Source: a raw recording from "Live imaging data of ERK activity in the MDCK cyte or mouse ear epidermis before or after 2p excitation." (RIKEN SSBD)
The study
The authors use 2paRAF, an optogenetic RAF1 switch built on CRY2 fused to mTagBFP2, which absorbs two-photon light and passes the energy to CRY2. Light recruits RAF1 to the plasma membrane, upstream of ERK. The collection covers MDCK cysts, mouse organoids and the ear epidermis of living mice.

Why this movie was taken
It is the dark baseline, with no activating light, for 3D MDCK (dog kidney) cysts expressing 2paRAF and the nuclear ERK FRET sensor EKAREV-nls. Baseline, activation and follow-up are separate recordings, and only some are available. Left: sensor brightness (CFP + FRET), grey. Right: same field, hue is FRET/CFP ratio, blue (0.70 or less) through cyan, green (1.05) and yellow to red (1.40 or more); higher means more ERK activity, and saturated pixels are grey. Three frames, 5 min apart, 0 to 10 min; each is a 71-plane stack (1 µm steps, about 136 s) imaged at 840 nm. Panels are 254 µm wide. Brightness is a maximum projection and the ratio is read at the brightest depth, so near and far nuclei overlap. Hue outside nuclei is not a readout. Channel identity is inferred; there is no registration.

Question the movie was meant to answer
What is ERK activity in the cyst cells before photoactivation, and does it vary between cells or over time?

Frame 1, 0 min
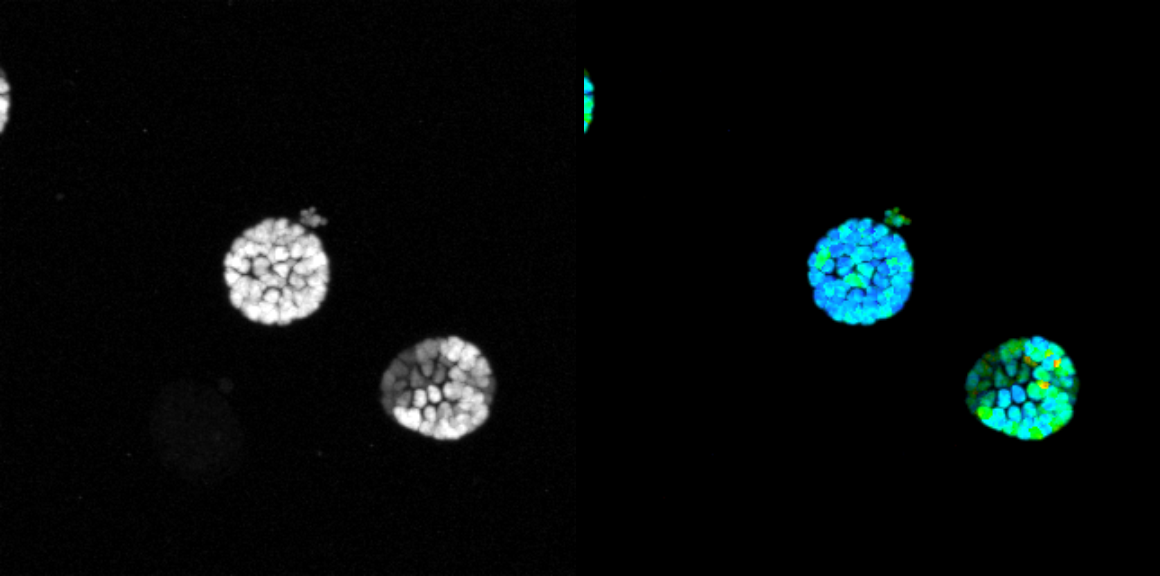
Each MDCK cyst is a hollow ball of kidney epithelial cells, normally one layer thick with apical surfaces facing a lumen; here only the nuclei are labelled, about 45-50 µm across the whole ball. In these cells, growth factor receptors act through RAS to recruit RAF at the plasma membrane, and RAF drives MEK and then ERK. 2paRAF lets light replace that recruitment step. Active ERK phosphorylates EKAREV-nls, which folds and raises FRET/CFP, with phosphatases reversing it. This dark recording asks what the pathway does before RAF is switched.

Basal ERK activity already differs between cysts and between cells. The cyst with the small cluster beside it has mostly low ratios (median about 0.83), with a few intermediate nuclei. Its neighbour is more mixed (median about 0.91): low nuclei near its middle, many intermediate ones and a few high spots. A third cyst, cut off by the image edge, shows a few low-to-intermediate nuclei. Stochastic ERK activation has been seen in other MDCK cysts (PMC6387119), and EGFR ligands carry ERK waves between migrating MDCK cells (PMC8548211); one time point cannot separate pulses from stable differences. A sector of the mixed cyst is dim, probably from weaker sensor expression, so its ratios, like the high spots where nuclei overlap, are less secure. The cluster of small bodies is probably extruded or dying cell fragments, so its ratio should not be read as signalling.

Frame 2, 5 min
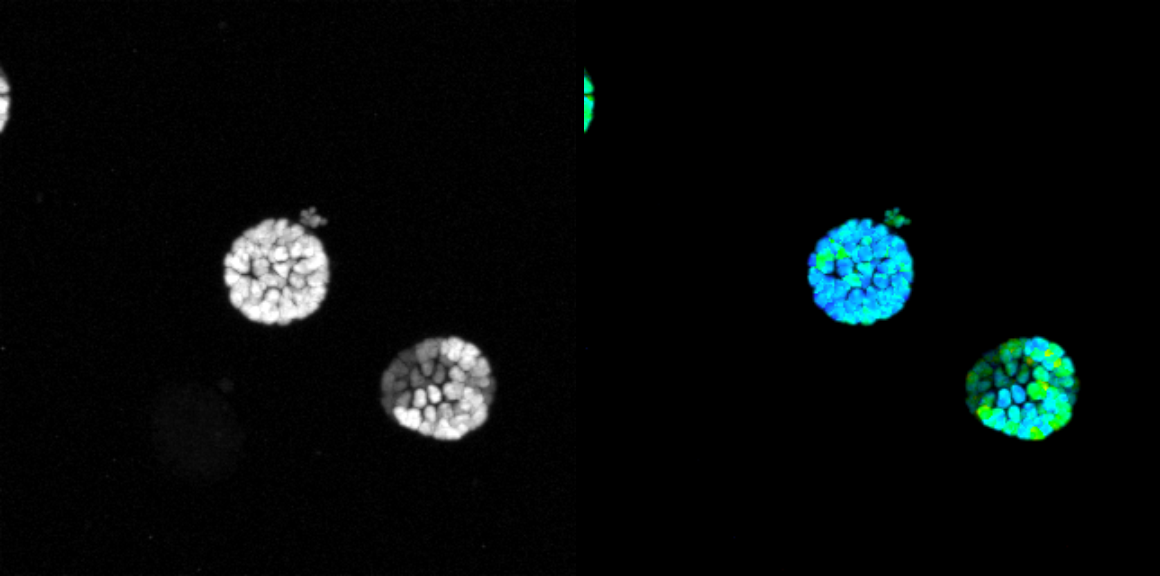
Basal ERK activity keeps its pattern in the two complete cysts over these 5 min, while the cut-off third cyst starts to rise: one of its few visible nuclei goes from a ratio of about 0.87 to 0.94, and the part next to it hardly changes.

The low cyst stays mostly low (median 0.83 at both times), but beside a nucleus already at an intermediate ratio, another spot climbs from about 0.83 to 1.02, while an intermediate nucleus near the centre slips slightly. Local EGFR ligand release could link the adjacent pair. However, the nuclei at this spot also change outline more than anywhere else in the cyst, so one nucleus shifting over another could give the same jump. A cell nearing division is another possibility, since EKAREV also responds to CDK1 and its ratio rises just before mitosis (PMC8548211).

In the mixed cyst, the two low nuclei near the middle remain low while several neighbours stay intermediate or edge upward and one dips. Cells sharing one epithelium therefore probably hold different balances of RAF-MEK drive and phosphatase activity. ERK pulses last 20-30 min in a mammary epithelial line (PMC6387119), so this persistence does not rule them out. The hottest spots soften; being smaller than whole nuclei, they are weak evidence of ERK switching off.

Neither complete cyst rises as a whole, so scanning at 840 nm is not obviously driving the pathway there through 2paRAF; the third cyst keeps the question open.

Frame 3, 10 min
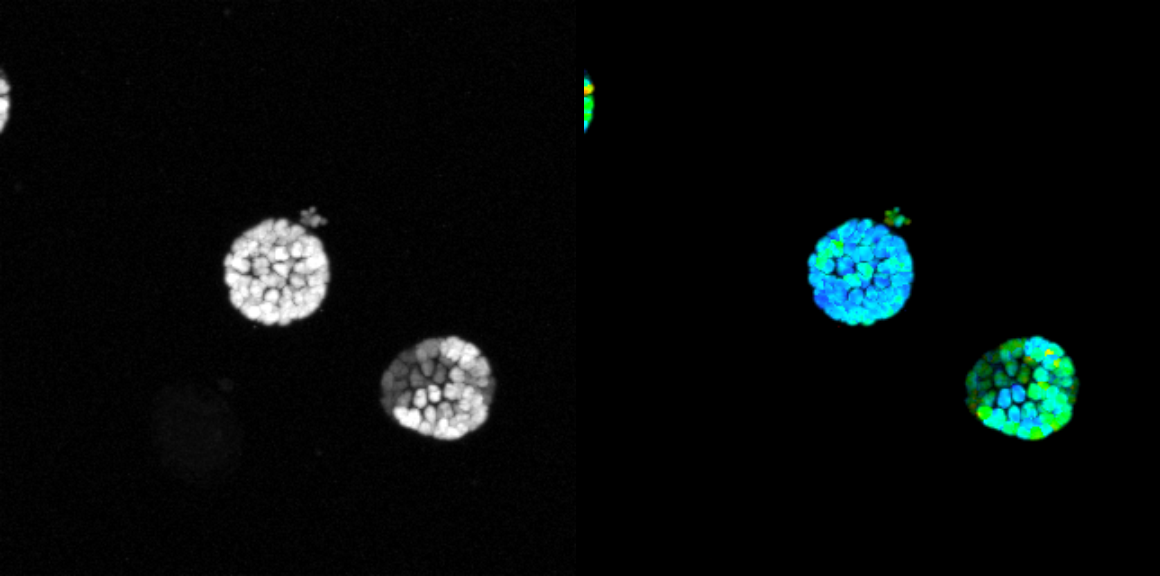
Basal ERK activity now rises clearly in the cut-off third cyst, while the two complete cysts stay near their own levels. Its visible part climbs from a median ratio of about 0.95 to 1.02, and the nucleus that had already begun to rise reaches about 1.12, with its hottest part above 1.2. Sensor brightness there is steady, and the step is several times the usual shift of a single nucleus in the other cysts. It probably marks an ERK pulse, but with so few nuclei at the image edge, a wave through the cyst cannot be told from one active cell.

In the low cyst, the spot beside the intermediate nucleus falls from about 1.02 to 0.90 while the place directly next to it rises from about 0.89 to 1.04. Nuclei here again change outline, so one raised nucleus may have moved rather than one cell switching off and another on; this does not settle whether activity spread. A nucleus near the centre edges up.

In the mixed cyst, the two low nuclei stay low; of the two just beyond them, one falls and the other rises, and a few nuclei on the brighter flank edge up. The small overall gain (about 0.02) comes largely from the dim sector, where the ratio is least secure. The high spots go separate ways, one fading further and another rising, so they still say little about ERK in whole cells.

The two complete cysts show no strong shared rise, so there is still no clear sign that imaging engages 2paRAF in them, though the third cyst leaves some doubt. Photoactivation would start from this uneven baseline, so each cell is best compared with itself.

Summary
MDCK cysts keep ERK under local control: receptors and RAS recruit RAF, RAF drives MEK and ERK, and phosphatases and feedback oppose them. EKAREV-nls reports this balance in each nucleus, and 2paRAF would add light-driven RAF recruitment, though no activating light is given here. At 0 min, one complete cyst has mostly low ERK activity and its neighbour is mixed. Both keep these levels at 5 and 10 min (median ratios about 0.83-0.84 and 0.91-0.93). In the low cyst, one small patch beside an intermediate nucleus reaches an intermediate ratio at 5 min, and at 10 min the raised spot lies just next to it; nuclei in this patch change outline, so movement, overlap or a cell near division could explain it as well as ERK. In the mixed cyst, two central nuclei stay low throughout, while others shift in both directions. The partly visible third cyst shows the largest change: its visible median goes from 0.91 to 0.95 to 1.02, and one nucleus from about 0.87 to 0.94 to 1.12. The cysts themselves do not drift, and apart from that patch there is little visible rearrangement.

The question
The movie answers partly. Before photoactivation, ERK activity is not uniform: the 0 min frame already shows mostly low ratios in one complete cyst and low to intermediate ratios, with a few high spots, in the other. These differences persist at 5 and 10 min. Whether the low ratios are zero activity cannot be told without a MEK-inhibitor floor. Most nuclei shift only by about 0.03-0.04 per step, and the cut-off cyst rises, so the baseline also varies over time. Three time points cannot define pulse frequency or duration, and overlapping nuclei and noise limit small changes. The two complete cysts show no strong shared rise. In a later recording of the same field, made after one-photon activation, their medians jump to about 1.09 and 1.31, then fall under the same 840 nm imaging, so any imaging effect here is far weaker than real activation. Without an unswitched control, slight 2paRAF activation by imaging cannot be excluded.

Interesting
1. The cut-off cyst rises over 10 min. This could be a local ERK pulse or wave, or imaging-driven 2paRAF activity in one cyst. I have moderate confidence in the rise, because brightness is steady and the same nuclei respond in the later activated recording, but low confidence in its cause, because few nuclei are visible and edge errors are possible. Image it whole every minute, with and without EGFR inhibitor, alongside cysts lacking 2paRAF.

2. Two similarly sized cysts hold different ERK ratios. They may differ in growth factor supply, polarity, 2paRAF level or dark activity. I am fairly sure of the ratio difference, less sure that it is ERK, since mTagBFP2 bleed-through could lower the ratio. The low cyst also climbs less in the later activated recording, which would fit a lasting difference in 2paRAF or in the readout. Measure 2paRAF per cyst, add MEK inhibitor to find the floor, and stain phospho-ERK.

3. One cyst has a contiguous dim sector, and a barely visible round body lies in the field. Related cells may have silenced the sensor, and the faint body may be a cyst with almost none. The dim sector is clear; its clonal origin is a guess. Trace lineages from single cells and stain all nuclei with a far-red DNA dye.

